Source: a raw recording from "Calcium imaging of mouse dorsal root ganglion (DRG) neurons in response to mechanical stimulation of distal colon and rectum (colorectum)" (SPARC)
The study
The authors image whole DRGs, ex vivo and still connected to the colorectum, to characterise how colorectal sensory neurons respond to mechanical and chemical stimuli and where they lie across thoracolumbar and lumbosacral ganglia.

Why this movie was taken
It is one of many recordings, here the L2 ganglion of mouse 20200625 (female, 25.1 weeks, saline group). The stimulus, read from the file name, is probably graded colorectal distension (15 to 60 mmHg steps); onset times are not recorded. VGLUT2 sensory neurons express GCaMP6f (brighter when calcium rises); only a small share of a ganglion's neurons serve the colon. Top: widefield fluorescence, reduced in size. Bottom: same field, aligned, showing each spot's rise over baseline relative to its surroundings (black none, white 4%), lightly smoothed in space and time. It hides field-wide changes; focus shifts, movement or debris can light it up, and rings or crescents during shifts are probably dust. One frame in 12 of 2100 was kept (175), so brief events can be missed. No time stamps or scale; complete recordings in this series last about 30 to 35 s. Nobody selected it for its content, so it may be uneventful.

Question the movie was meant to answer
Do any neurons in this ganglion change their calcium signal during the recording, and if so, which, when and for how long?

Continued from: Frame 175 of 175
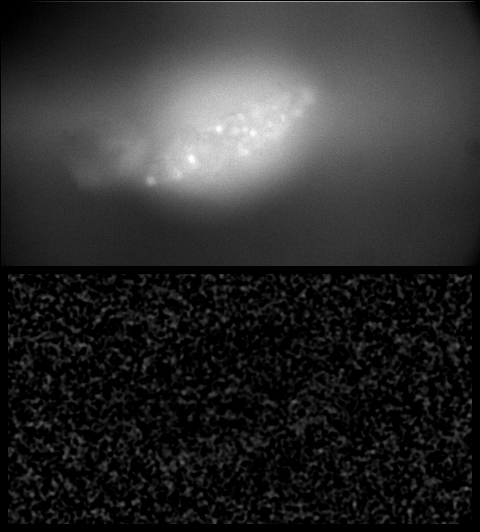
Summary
The L2 ganglion houses sensory neurons, only a few of which serve the colorectum. Tracing in male mice found distal-colon neurons mainly in L6, with far fewer in S1 and T13 to L1, and did not list L2 (PMC11263295). Stretch of the gut wall opens mechanically gated channels in their endings. Spikes can then invade the soma, where calcium entry brightens GCaMP6f. Here the bright, resolved somata showed no convincing rise. One dim, soft-edged neuron near the margin, short of the far tip, brightened repeatedly by about 1 to 2%. Assuming the usual 30 to 35 s recording, its rises came at about 3 to 4 s (frames 16 to 21), 10 to 12 s (56 to 59), 18 to 21.5 s (104 to 108) and, longest and strongest, 21.5 to 27.5 s (126 to 137).

The tissue also moved. The ganglion jumped at about 5 to 6 s (frames 31 to 32) and recoiled only partway. It stayed slightly displaced and was then carried to its farthest point at frames 62 to 63 before letting go by 67. It was displaced again at 15 to 19 s (frames 89 to 95) and 21 to 26 s (121 to 128), and mildly from about frame 160 to the end. It lay close to its starting position at frames 97 to 120 and 130 to 150, and in between but still at 68 to 88.

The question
One neuron probably changes its calcium signal; the others do not detectably. The candidate rises last roughly 1 s each, except the last, which lasts 2 to 2.4 s, peaks near frame 132 and is gone by 138. Weaker brightenings at 62 to 63, during the largest movement, and at 113 to 114 and 151 to 152 are doubtful. The rise at 104 to 108 came while the tissue was still, and the one at 126 to 137 grew as the displacement collapsed and ended with the tissue steady, so it does not follow overall movement. Caution remains because the signal is small and a dark thread beside the cell shifted during the rises near 18, 57 and 131. In the other resolved somata, a brief soma-sized rise of about 1.5% would have been detectable, so strong firing there is unlikely. Arcs and flank haze followed the displacements and are dust edges, tilt or defocus. Isolated spikes, deep cells and events between kept frames could be missed. Without stimulus times, neither the bursts nor the silence can be tied to distension.

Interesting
1. One dim neuron brightens again and again while its neighbours stay quiet. It could be a colonic afferent responding to distension, a neuron serving another target, or a spontaneously active cell. I am moderately confident that it is calcium and unsure of the trigger. Full-rate traces, confocal imaging at that depth and repeated, time-stamped distension would show whether the bursts are real and locked to pressure.

2. The ganglion moved repeatedly, and two displacements (peaks near frames 62 to 63 and 95) built more slowly than they released. I am sure of the movement and unsure of its cause. Pressure steps or contraction of the attached gut might pull the nerve. However, a closely related preparation keeps nifedipine in its bath (PMC6513768), and if that was done here contraction is less likely. Recording gut pressure alongside imaging and pausing perfusion would separate gut, bath flow and drift.

3. A few somata stayed much brighter than their neighbours throughout, yet the cell that varied most was a dim one. High resting brightness could mean higher GCaMP6f expression, higher resting calcium or shallower position, and is no guide to firing. A calcium-insensitive reference fluorophore, optical sectioning, and a final potassium depolarisation, which would also show that silent cells can respond, would help.

